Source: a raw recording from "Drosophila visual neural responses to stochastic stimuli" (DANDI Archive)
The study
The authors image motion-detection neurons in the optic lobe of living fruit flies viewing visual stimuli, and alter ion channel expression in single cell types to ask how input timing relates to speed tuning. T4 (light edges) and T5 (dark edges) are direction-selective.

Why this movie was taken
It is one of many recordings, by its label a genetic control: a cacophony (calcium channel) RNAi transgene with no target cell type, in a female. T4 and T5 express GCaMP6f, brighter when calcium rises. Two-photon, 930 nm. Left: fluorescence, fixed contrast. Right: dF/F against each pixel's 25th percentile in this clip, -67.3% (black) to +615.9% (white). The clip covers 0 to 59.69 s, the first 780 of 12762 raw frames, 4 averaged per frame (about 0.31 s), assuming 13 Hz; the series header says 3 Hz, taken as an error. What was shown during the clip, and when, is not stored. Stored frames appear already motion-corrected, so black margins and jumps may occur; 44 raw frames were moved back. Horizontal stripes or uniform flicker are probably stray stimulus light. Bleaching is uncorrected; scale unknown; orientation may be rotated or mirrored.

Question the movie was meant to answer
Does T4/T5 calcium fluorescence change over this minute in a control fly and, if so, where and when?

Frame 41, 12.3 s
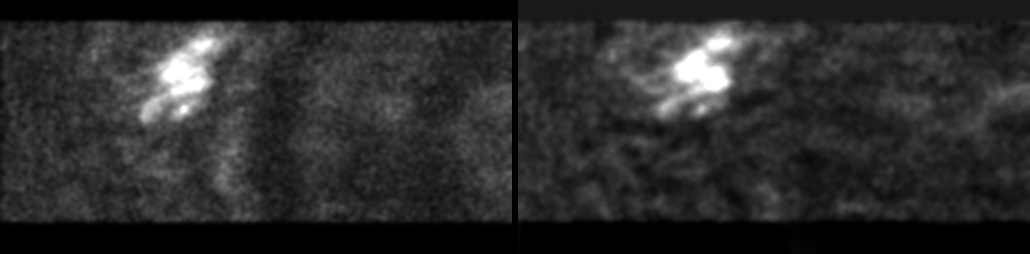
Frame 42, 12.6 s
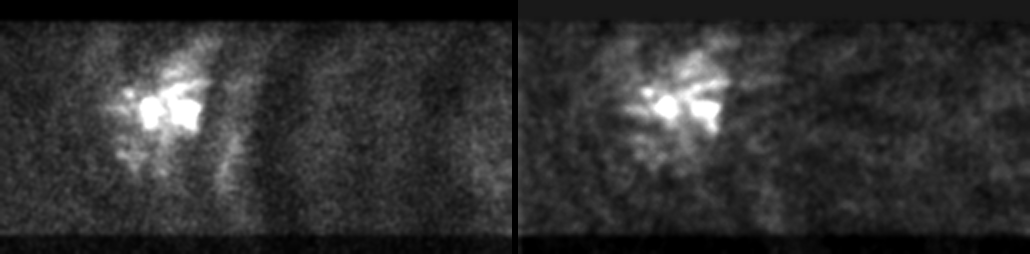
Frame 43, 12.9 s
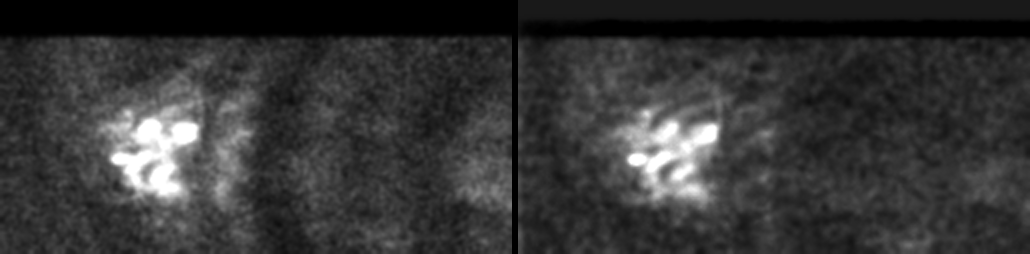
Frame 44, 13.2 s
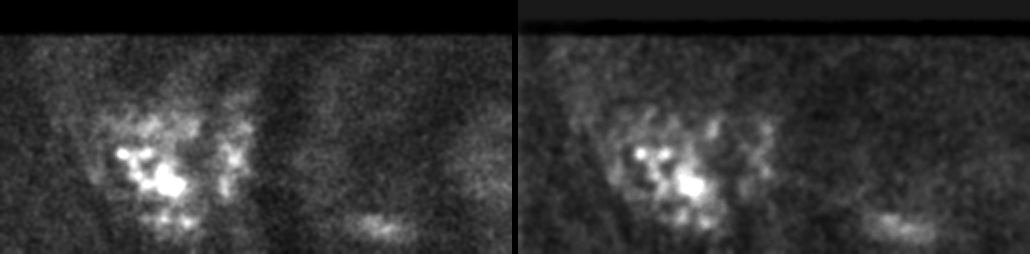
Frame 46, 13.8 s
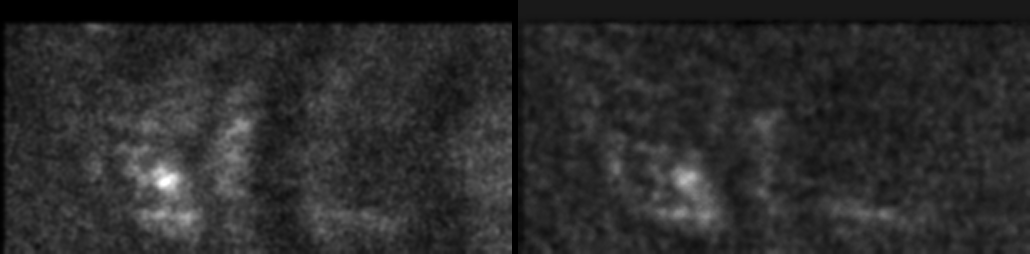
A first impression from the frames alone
A possible 49 s cycle of four edge passes. Seen: the pattern of about 8.6-10.2 s (kinked band stretch, edge cluster, patch beyond the gap) returns at 57.8-59.7 s. In between, background light rises, falls, rises and falls, accompanied by sweeps away, away, toward and toward relative to the landmark spot. Inference: the cycle is light edge one way, dark edge the same way, light edge back, dark edge back. This predicts another sweep away from the landmark spot shortly after the clip, near 61 s on the assumed 13 Hz clock. The third response also includes a sweep away from the landmark spot beyond the gap, which does not fit neatly.

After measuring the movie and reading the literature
A 49-second stimulus cycle, seen through neurons
A fly's motion-detecting neurons light up in waves that run one way twice, then back twice, and the opening pattern then returns after about 49 seconds; most other flies in the dataset do the same on similar timing, so this is probably a repeated visual test of light and dark edges.

The tests that would settle this in the fly itself could not be run: the clip stops at 59.7 s, before the predicted sweep near 61 s, and neither the rest of the recording nor the stimulus file was available. What follows rests on about 1.2 rounds in each of six flies.

T4 and T5 cells form a map of the visual field, so an edge crossing the screen should send a wave of calcium across the tissue and an edge coming back should reverse it. That is what the movie shows. The kinked band, lower-edge cluster and upper-right patch of 8.6-10.2 s return at 58-59.7 s, matching pass 1 at r 0.64-0.75 against at most 0.51 for any other pass in frames 190-195. The best lag is 49.2 s, r 0.45, against 0.20 at 24.6 s; three dimmer frames of nine are nearer pass 3. Background light rises and falls twice, and the waves run away, away, toward, toward. A contrary wave beyond the gap in pass 3 is real but seen once.

The other flies show an outside clock. The bright-dark cycle is present in six of six. The reversal of waves between first and second pair is present in five of six; 15982339 is unclear. The opening pattern returns at 48.0-49.2 s in four of six; 15982339 slightly prefers 25.5 s and 15982661 has too little signal. In 15983057 the second round starts earlier and its last five frames follow pass 1 into the sweep, although its preceding seven frames resemble pass 3 more. Older peak-time maps gave mixed opposition.

Could processing have made this? Averaging four frames blurs waves but cannot reverse them. The black margins and moved frames distort the change panel, so measurements used the fluorescence panel, registered and high-pass filtered. Frames 29-34 and 190-195 differ in margins and noise, so it is no splice. The one-minute excerpt does limit the claim: it cannot separate a 49 s cycle from a longer fixed sequence. All times assume 13 Hz.

Best account: light then dark one way, then light then dark back, repeated. Reversal and brightness order are seen; that the stimuli are edges, and that light drives T4 and dark T5, is inferred. Opening T4/T5 sessions with such edges to find cells is published practice elsewhere (PMC13211874). The source paper could not be opened. The result is ordinary; what is left is a recovered stimulus schedule.

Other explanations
1) A 24.5 s cycle, each light/dark pair identical. For: background repeats at about 24.5 s in 6 of 6; 15982339 returns best at 25.5 s; 15983057 is close (0.46 vs 0.38) with its early frames nearer pass 3. Against: sweep direction reverses between pairs in 5 of 6 flies. About 0.05.
2) Pseudorandom or longer sequence in which pass 5 happens to repeat pass 1. For: about 1.2 blocks seen; a published protocol uses four directions in pseudorandom order. Against: the same order of directions in 5 of 6 flies and return at a similar lag in 4 of 6. A fixed longer sequence remains possible. About 0.1.
3) Slow full-field brightness ramps with no motion, different parts of the map crossing threshold in turn. Against: two brightenings sweep in opposite directions in 5 of 6 flies. About 0.03.
4) Brain movement, registration error or spontaneous rhythm. Against: timing shared by 6 of 6 flies; return and reversal remain after rigid registration and high-pass filtering in all flies tested. Below 0.02.

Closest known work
Nearest opened: PMC13211874. T4/T5 recordings always start with light and dark edges moving in four directions at 20 deg/s, used to pick out T4 and T5 terminals by contrast, direction and response time. Same: light/dark edges in opposite directions opening the session. Differs: four directions, pseudorandom order, a different laboratory. Left as new: only the timing and order of this dataset's opening block, which is record-keeping rather than biology.
PMC5047565 (opened): T4/T5 GCaMP5 in lobula plate under gratings, with direction-specific regions. Differs: gratings, no timed sweeps.
PMC5582866 (not opened; abstract): T4 responds to brightness increments, T5 to decrements, four directions. Same expectation, different stimuli.
PMC8769539 (not opened; abstract): T4/T5 populations encode global motion.
PMC6797552 (not opened; abstract): the second chiasm inverts the anteroposterior axis between medulla and lobula, a possible, untested reason for the contrary sweep.

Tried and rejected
Stray-light ramp shape, same versus time-mirrored, to read edge direction without neurons: small, inconsistent differences, not used. Frame-similarity diagonals, same versus reversed order: weak and mixed, e.g. main passes 1-3 0.27 vs 0.22. Peak-time maps: same-direction pairs agree (1-2: 4 of 4 testable, 0.72-0.94; 3-4: 5 of 6, 0.74-0.96, but 0.02 in 15982339), opposite pairs mixed; replaced by the flow test. 15982661: no usable return signal. 15982339: black margins corrupt its 5th percentile, so its median was used and rows were cropped. Not run because unavailable: full-recording autocorrelation, stimulus file, raw frames after 780.

